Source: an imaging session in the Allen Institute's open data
# When a picture stays too long, some inhibitory cells act as if it had gone

A fifth of the inhibitory neurons recorded in this mouse's primary visual cortex were much more active in front of a blank screen than in front of a striped one. Stripes held them down, but the hold could fail. When the same stripes stayed on for ten seconds or more, these cells and many of their neighbours sometimes surged together, in the largest cases as high as they went when the screen really was blank. The next change of picture brought them down again.

Slow changes also filled the first few seconds. Under horizontal stripes that never moved, one set of inhibitory cells peaked after a third of a second. A second set, near the brain surface, peaked after one second, and a third, deeper set was still climbing after six. Vertical stripes evoked little beyond the first peak.

## The circuit and the experiment

Cortical inhibition comes from several families of interneurons. Parvalbumin (PV) cells inhibit the bodies of excitatory neurons, and somatostatin (SST) cells inhibit their dendrites. VIP cells and SST cells inhibit each other. Layer 1, just under the surface, has its own interneurons, which act on the tips of dendrites. Here all families carried the calcium indicator jGCaMP8s, so any family name given to a group of cells below is a guess.

The session followed 568 interneurons at eight depths from 44 to 320 µm. Each was sampled about nine times a second for an hour. Activity is given as a percentage change in fluorescence from the cell's own level over the surrounding five minutes.

The mouse, a 103-day-old male on a running disc, was in an early stage of learning to lick for water when a picture changes. A stationary grating stayed on the screen until a grating at right angles replaced it, with no gap. There were two vertical and two horizontal gratings, each the 180° rotation of its twin. (I take the logged 0° as vertical, by convention.) There were 356 changes. A grating typically lasted 8.4 s, but premature licks and sham trials, in which nothing changed, stretched some to as much as 44 s. The recording includes 20 s before and after the task with no logged stimulus, which I take to be a blank screen.

The mouse worked for 17 minutes and then largely quit licking, though it ran for most of the hour.

## 1. Cells that prefer a blank screen escape from an old grating

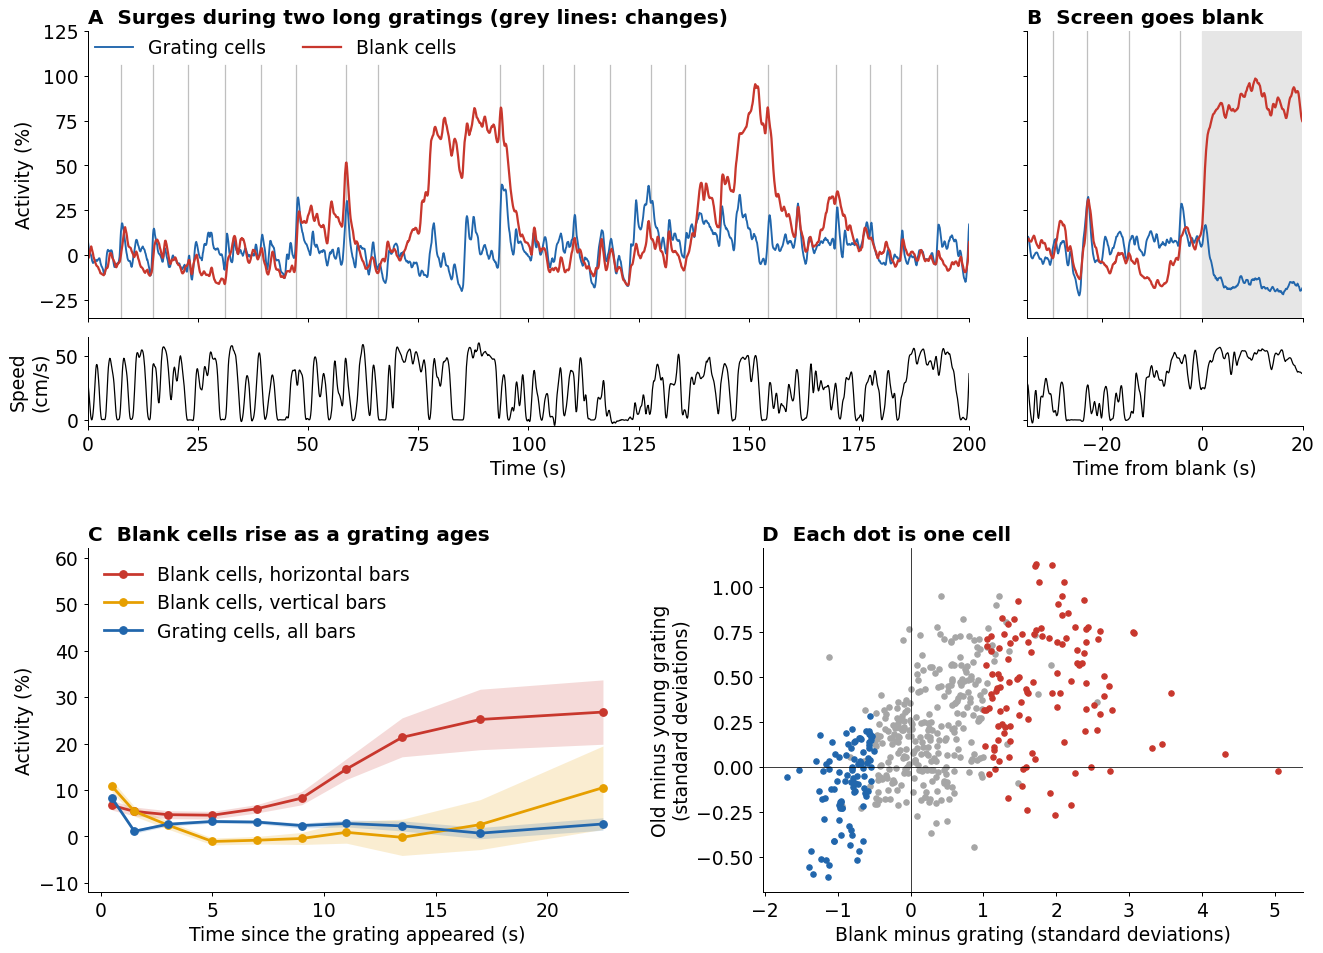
The two blank periods picked out the ends of a continuum. At one end, 120 "blank cells" (21%) were clearly more active in both. At the other, 101 "grating cells" (18%) were less active in both. When the last grating vanished, blank cells rose by 81% and grating cells fell by 29% (panel B). Blank cells rose only about half as high in the opening blank.

During the task the blank cells surged up to 20 times, counting episodes in which their average stayed above 40% for at least two seconds; slightly different sets of blank cells give about a dozen. The median surge peaked at 59% and lasted 4 s, and the longest lasted 18 s. Panel A shows two of the largest. Sixteen of the 20 began under a grating more than seven seconds old, although such gratings filled only 31% of the time, a bias far beyond chance. A change arriving during a surge more than halved activity within three seconds. Without a change, activity held its level.

The rise also appears without singling out surges. Across all 42 gratings that lasted at least 14 s, blank cells were on average 12 to 14 points higher after the twelfth second than at four to seven seconds. Grating cells were 2 points lower. Escape was far from certain, however: only about a quarter of the long gratings produced a full surge.

Surges spread well beyond the blank cells. Nearly half of all the interneurons joined in, and only a third of those were blank cells. Across the population, cells that preferred the blank screen rose more under an old grating (correlation 0.56, panel D), though among blank cells a stronger preference meant no larger rise. The match was mainly to the closing blank (0.65) rather than the opening one (0.1 to 0.3). An old grating therefore mimics a picture that has just vanished better than it mimics blankness in general.

The mouse ran at 25 cm/s both early and late in these gratings, and 14 of the 20 surges came with no licking. The rise survived subtracting the whole signal of the neuropil, the mesh of fibres around the cells. Running may permit the escape. After the mouse quit, blank cells under old gratings averaged over 30% while it ran and about 0% while it stood, but the standing figure rests on just 55 s, mostly from two pauses spent licking.

Other work shows that VIP cells are driven by running and suppressed by high-contrast gratings, and that SST cells have the complementary contrast tuning (Millman et al., 2020, eLife). My guess is that many blank cells are VIP cells. As the drive from an unchanging picture wanes, their inhibitors would weaken until running could tip the balance. Mutual inhibition would make the tipping abrupt and occasional, as it was here.

The cortex did not simply lose the picture. Grating cells held steady during surges (up 4 points), and the population still identified the correct grating in 19 of the 20. Only part of the circuit entered its blank-screen state.

A rival reading is that the cells signal an overdue change. VIP cells ramp up when an expected image is omitted (Garrett et al., 2020, eLife), though such ramps can arise without prediction (Huang et al., 2026, Science Advances). The rise here tended to be larger after a run of short gratings, but not reliably. Surges were no rarer after the mouse had quit, and the rise depended on the orientation of the bars (finding 3). A burst of arousal, which the sudden closing blank might also provoke, remains possible, since no pupil measurements were available.

## 2. Under horizontal bars, activity moves between depths over seconds

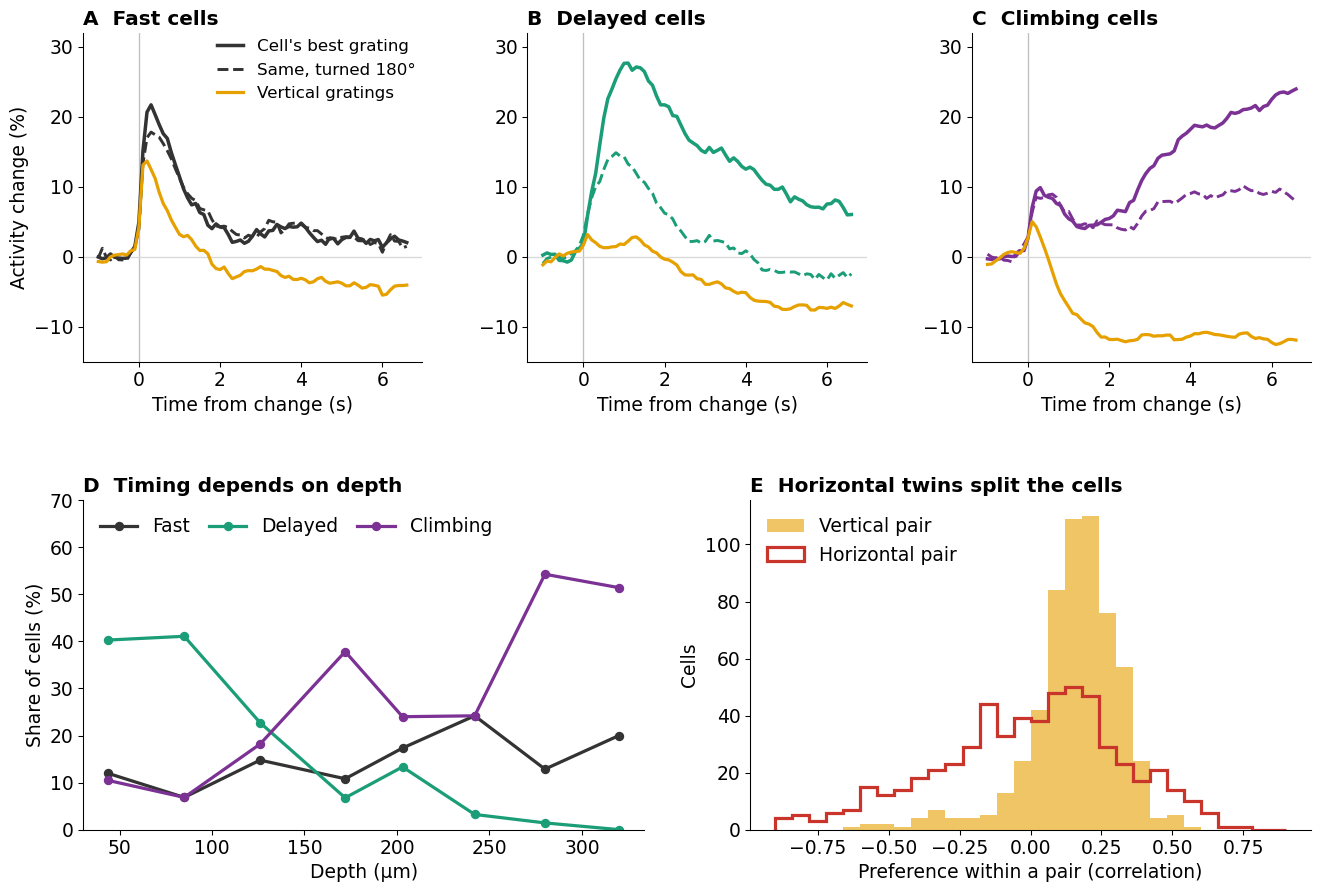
A change first reached most interneurons at once. Activity rose within one imaging frame, and 459 cells (81%) were significantly raised in the first half second, by a median of 6%. Few were lowered. Some of this shared response may be neuropil, but 335 cells kept it when the whole neuropil signal was subtracted. Sham changes evoked nothing detectable.

After that the cells diverged. On lick-free trials, 348 had a strong response whose timing repeated in separate halves of the data. The sizes below are for each cell's best grating, which was usually horizontal. Panels A to C show trials that were not used to sort the plotted cells.

The 91 fast cells peaked at about 0.3 s, at roughly 22%, and had lost half of that by one second. They were found at every depth and answered all four gratings.

The 101 delayed cells peaked at 1.1 s, at about 26%, and took three to four seconds to fall by half. Vertical gratings raised them by only 3 to 4%. They made up 42% of cells in the top 100 µm, roughly layer 1, but only 2% at 242 to 320 µm. While the mouse was still working, their peak came later, at about three seconds, after it had collected its water. Only a fifth were blank cells, yet the group rose at the closing blank and joined the surges as strongly as blank cells did.

The 156 climbing cells gave a small first response and then grew, from about 6% at one to two seconds to 23% at six seconds. When vertical bars replaced horizontal ones, the group instead fell by about 11% and stayed down. Climbers had the opposite distribution to delayed cells: 9% of cells in the top 100 µm and 44% at 242 to 320 µm (panel D). They rose far less during surges.

The climb was not sluggishness of the indicator. These cells took about 2.9 s to get halfway up but fell halfway down within 0.8 s of the next change. They also climbed during uninterrupted running and while the mouse worked, whereas the neuropil around them barely climbed at all.

Over ten seconds of a drifting grating, PV and VIP cells are known to increase their responses while most SST cells decline (Heintz et al., 2022, Nature Communications). The climbers could be PV cells gradually released from SST inhibition. The delayed cells lie where NDNF interneurons do; those layer 1 cells give prolonged dendritic inhibition and are themselves restrained by SST cells (Abs et al., 2018, Neuron). If these identities hold, inhibition lands on dendritic tips soon after horizontal bars appear, shifts towards cell bodies, and returns to the tips during a surge.

## 3. The slow responses care which grating it is

Horizontal bars sustained more inhibitory activity than vertical ones. At four to six and a half seconds, 400 cells were more active under horizontal gratings and only 51 under vertical, after allowing for running. The late rise of the blank cells followed the same rule. It averaged 21 points under long horizontal gratings and appeared in 19 of 22. Under vertical gratings it averaged about 5 points and appeared in 10 of 20, no more than chance (difference p = 0.003; first figure, panel C).

Cells also distinguished twins with the same orientation. Fast cells treated a grating and its 180° rotation much alike, but climbing cells reached 23% for one and only about 8% for the other. The choice of twin explained over a quarter of the sustained trial-to-trial variation in 82 cells for the horizontal pair, with both twins well represented. Only 10 cells did as well for the vertical pair, where most shared one weak bias (panel E above). Within half a second of a change, the population identified the horizontal twin on 97% of held-out trials and the vertical twin on 71%.

The two slow groups disagreed about which twin was better. Of the 101 delayed cells, 91 preferred the same horizontal grating. Climbing cells favoured its twin by about two to one. No single picture therefore drove both groups fully.

Rotating a grating by 180° probably moves its light and dark bars, so these cells may be reporting what covers their own patch of the visual field. Consistent with that, twin preference among deeper cells shifted modestly across the 400 µm of cortex in view (correlation 0.31 with position).

Eye movements might explain the difference between orientations. Head-fixed mice move their eyes mainly sideways (Meyer et al., 2020, Current Biology). That would refresh vertical bars on the retina but leave horizontal bars in place, letting slow, position-specific effects build. One indirect test gave no support: fast cells did not burst more often between changes under vertical bars than under horizontal ones (6.3 against 7.0 times a minute). An accident of where the bar edges fell on this patch of cortex could explain the difference too.

## 4. Running lifts most cells in one step, and some also track speed

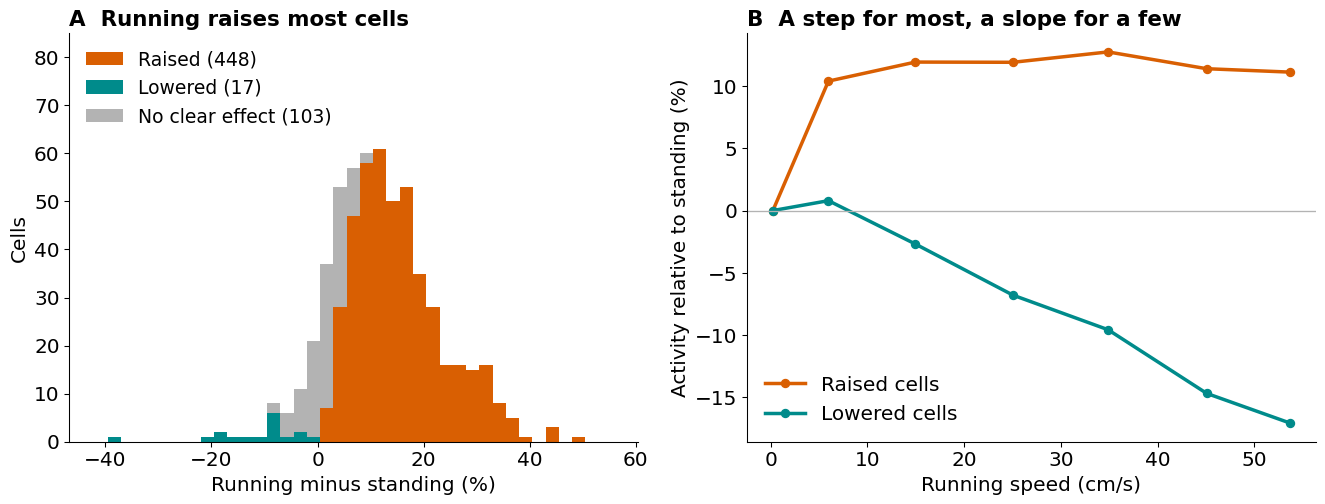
In the second half of the session the mouse alternated between sprints and stops. Running raised activity in 448 cells (79%), by a median of 14%, and lowered it in at most 17 (3%). Each cell's effect was stable, correlating at 0.92 between the earlier and later parts of this period. The share raised was smallest nearest the surface and largest at the deepest level (97%), with no steady gradient between.

On average, speed hardly mattered to the raised group. It gained 10% below 10 cm/s and 11% above 50 cm/s. That flat average hides opposing slopes: about a fifth of these cells declined as the mouse sped up, and about a tenth rose further. The lowered cells gave a burst as running began and then declined steadily with speed, reaching 17% below their standing level.

Running raised 72% of blank cells and 91% of grating cells, so it lifted both sides of the presumed competition. This agrees with reports that VIP, SST and PV cells all increase with locomotion during visual stimulation (Pakan et al., 2016, eLife). The step suggests a shared signal for being in motion, perhaps a neuromodulator. Running and the arousal that accompanies it cannot be separated here.

## 5. Few cells ignore the screen

Eighty-seven cells showed no significant response in the half second after a change, but 80 of these later distinguished the gratings.

By a stricter standard, the grating and the time since it appeared predicted less than 1% of held-out activity over the first seven seconds in only about a tenth of cells. Roughly half of those had barely any signal above noise and may have been silent, dim or out of focus.

The screen's influence was thus widespread, but it was usually modest. It predicted 7% of the median cell's moment-to-moment variation, and 49% in the best cell. Interneurons pool input from many neighbours, which probably gives nearly all of them some visual signal on top of larger fluctuations in brain state.

## 6. The cells keep reporting changes after the mouse quits

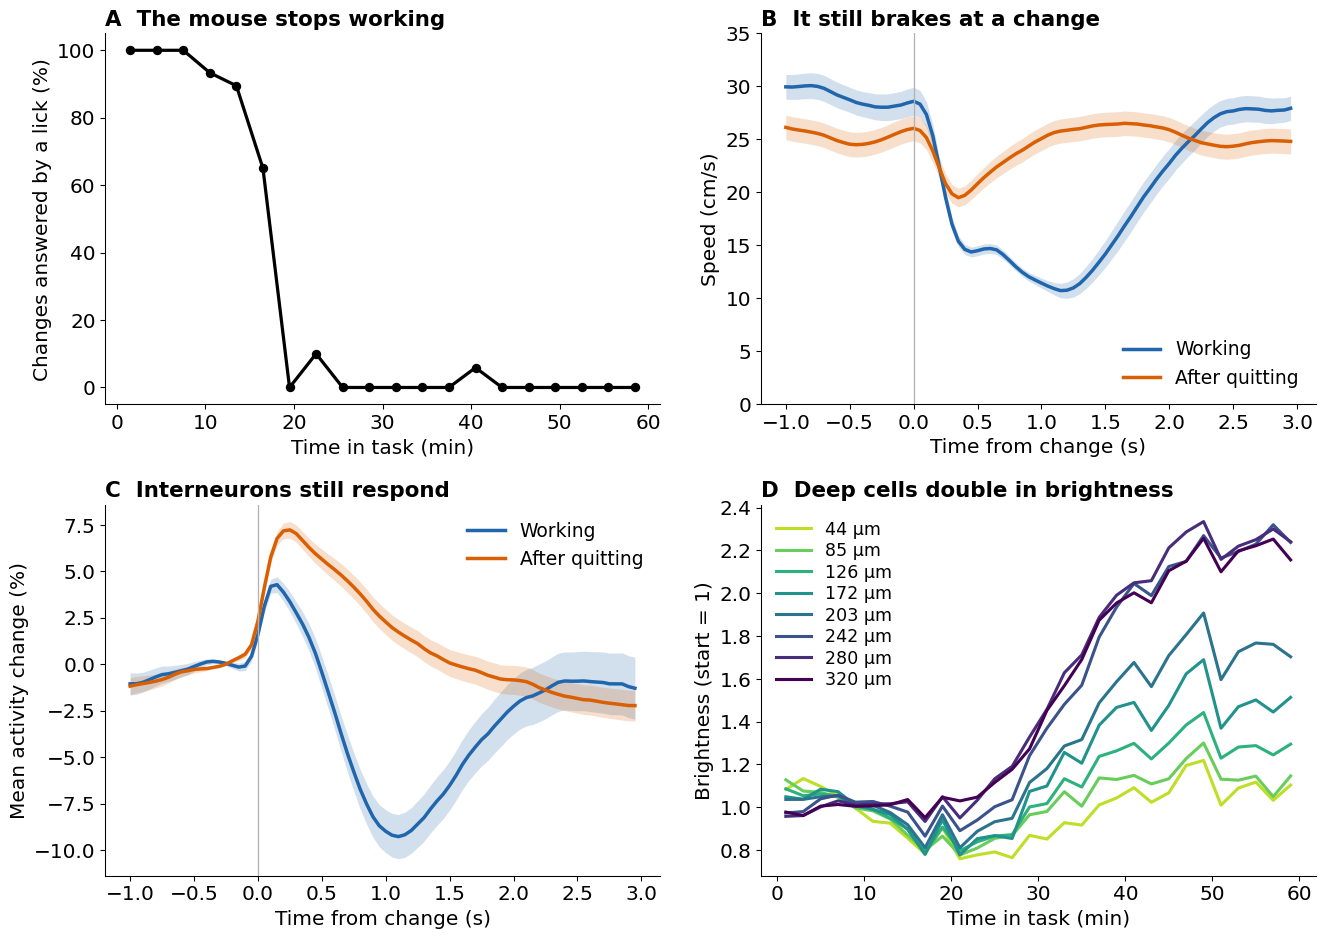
In the first 17 minutes the mouse licked within a second of 76 of 80 changes, typically after 0.53 s. Its spontaneous licking would have caught about a quarter. After earning roughly 0.74 ml of water, it answered just 3 of the next 275. It also received 24 free drops in that time and licked promptly for only two.

It still reacted to the changes. When running, it braked from 36 to 25 cm/s within about half a second of an ignored change, compared with 37 to 34 cm/s at random moments (panel B includes standing trials). The interneurons' first response was larger for ignored changes than for rewarded ones, 6.2% against 3.8%, and showed no decline over the remaining 43 minutes. It had already grown before the mouse quit, so the difference need not reflect engagement. The loss of licking probably reflects satiety acting beyond this circuit.

Rewarded changes were followed by an 8% dip in average activity at about one second. Ignored changes with similar slowing gave almost none. Reward is known to excite VIP cells across the cortex during early learning (Szadai et al., 2022, eLife), yet only about ten cells here were higher on rewarded trials, against hundreds lower. I would not call the dip a reward signal, though. It had largely faded by the last 20 rewarded trials, and nearly silent cells shared it, so tissue movement during drinking may contribute.

## 7. Deep cells double in brightness, probably without doubling their firing

Between about minutes 25 and 48, all 187 clearly active cells at 242 to 320 µm grew brighter. The median increase was 2.3-fold, or 1.6-fold before neuropil subtraction. The effect was graded with depth, and cells in the top 100 µm gained only 15% (panel D above).

This looks at first like deep inhibition building up in a disengaged animal. But the cells' signals scaled together. Their quietest moments brightened 2.2-fold, and their blank-screen signal 2.3-fold. Their response to a change stayed a constant share of their brightness, 6.0% just before the rise and 6.3% after. The focus shifted by little more than 2 µm from start to end.

The gain was not uniform, however. Most deep cells gained between 1.3- and 3.4-fold, and their neuropil only 1.3-fold. Clearer tissue could do this, since a sharper focus favours cell bodies over their background. Cell swelling reduces the light scattered back from brain slices (Mané and Müller, 2012, PLoS One). My guess is that the water this mouse had just drunk slightly swelled its cortex. Nothing here tests that, and an instrumental change or a real rise in resting calcium is not excluded. The earlier findings rest on changes over seconds, measured against each cell's recent level.

## What remains open

This is one patch of cortex in one mouse, with about twenty surges at most and only two blank periods. Molecular identification would test whether blank cells are VIP cells, delayed cells NDNF cells and climbers PV cells. Long gratings shown with eye tracking, on different schedules, would help separate adaptation, expectation and arousal. What the session does show is that interneurons under still horizontal bars had not settled after ten seconds, and that the most active ones depended on how long the picture had been there.

